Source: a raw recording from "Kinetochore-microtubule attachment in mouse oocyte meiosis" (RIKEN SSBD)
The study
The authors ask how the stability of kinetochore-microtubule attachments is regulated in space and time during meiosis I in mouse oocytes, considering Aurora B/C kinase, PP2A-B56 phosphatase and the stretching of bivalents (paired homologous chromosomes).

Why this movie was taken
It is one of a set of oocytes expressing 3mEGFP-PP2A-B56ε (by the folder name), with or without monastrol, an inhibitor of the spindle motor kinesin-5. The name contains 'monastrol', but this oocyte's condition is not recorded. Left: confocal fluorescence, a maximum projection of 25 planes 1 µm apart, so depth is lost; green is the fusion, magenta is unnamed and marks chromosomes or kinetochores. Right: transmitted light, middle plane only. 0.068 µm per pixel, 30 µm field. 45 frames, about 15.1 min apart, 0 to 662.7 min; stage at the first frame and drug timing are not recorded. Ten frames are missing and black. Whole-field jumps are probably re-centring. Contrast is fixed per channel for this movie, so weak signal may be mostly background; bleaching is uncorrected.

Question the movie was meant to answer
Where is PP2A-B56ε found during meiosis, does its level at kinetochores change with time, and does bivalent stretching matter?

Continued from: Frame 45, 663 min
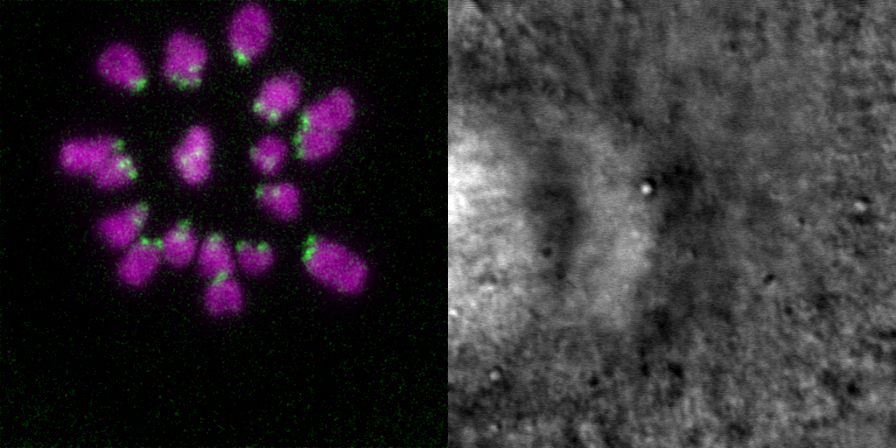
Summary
At meiosis I entry, the oocyte dismantles its nucleus and condenses paired homologues; microtubules then move these bivalents through their kinetochores, where PP2A-B56 is thought to oppose Aurora B/C and stabilise attachments. Here the nucleolus began to break up at 75-90 min. By 120 min nuclear breakdown was complete, and compact bivalents lay scattered without clear PP2A-B56ε foci. Possible foci appeared at 151-166 min and became clear by 211-256 min. Meanwhile the bivalents formed a rosette, with most foci facing a shared centre. Foci brightened steadily until about 437 min, gained little more up to about 560 min, then dimmed by roughly a quarter by 663 min. Bivalents kept sliding within a group about 16-17 µm across, which widened to 21 µm by 663 min. No plate or homologue separation appeared, even nine hours after breakdown. Cytoplasmic granules also became streaked toward the group, which did not happen in two oocytes of the set whose bivalents stretched between poles. This favours a monopolar, kinesin-5-inhibited spindle, but microtubules are unlabelled and treatment is unrecorded. Those two oocytes separated homologues about 5.5 and 6.5 hours after breakdown, so this one is late, but timing alone does not prove checkpoint arrest.

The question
The movie answers this partly. PP2A-B56ε is diffuse and largely outside the nucleus at 0 min, enriched in the nuclear region at 90 min, and later at probable kinetochores on inward bivalent ends, although no kinetochore marker confirms them and an inner-centromere pool is possible. Its level there rises with time: no clear foci at 120 min, a doubtful spot at 151, foci on most bivalents by 256, and more than twice that contrast by 422-437. Bleaching cannot explain this gain. Foci persist at 663 min, dimmer. Bivalents stay compact, so accumulation apparently does not need strong bipolar stretching. Another oocyte of the set supports this: its foci also rose over hours and reached about three quarters of their peak while its bivalents were still compact, before they stretched. A third, with a similar rosette, also gained foci. In a fourth, however, foci were bright within half an hour of breakdown and weakened as bivalents stretched, so the oocytes do not all agree. Contrast is set separately for each movie, so absolute levels cannot be compared, and whether stretching adds more stays open.

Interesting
1. The rosette expands late, mostly at 527-557 and after 602 min, while kinetochores stay facing inward; another rosette-forming oocyte of the set also widens late. The microtubule array may lengthen, or chromokinesins may push the arms. The widening is clear, but its cause is not, since flattening in depth could contribute. Test: measure distances in the 3D stacks with labelled tubulin, then deplete the chromokinesin Kid.

2. Diffuse PP2A-B56ε signal falls while foci grow. Kinetochores or centromeres may gain binding sites or affinity as meiosis proceeds, through BubR1 or Sgo2, which both bring B56 there in mouse oocytes (PMC12357305). I am fairly sure of the relative enrichment; bleaching may explain much of the diffuse loss. Test: quantify bleach-corrected foci, measure turnover by FRAP, and partly inhibit CDK1, mutate BubR1's B56-binding motif, or remove Sgo2.

3. PP2A-B56ε is depleted from the nucleus until 75 min, brightens there by 90 min, then spreads into a haze that is mostly gone by about 150-165 min. It may enter organelle-poor space through a leaky envelope, or be imported. The reversal is visible, but its mechanism is uncertain. Test: image every minute with inert dextran and an envelope marker.

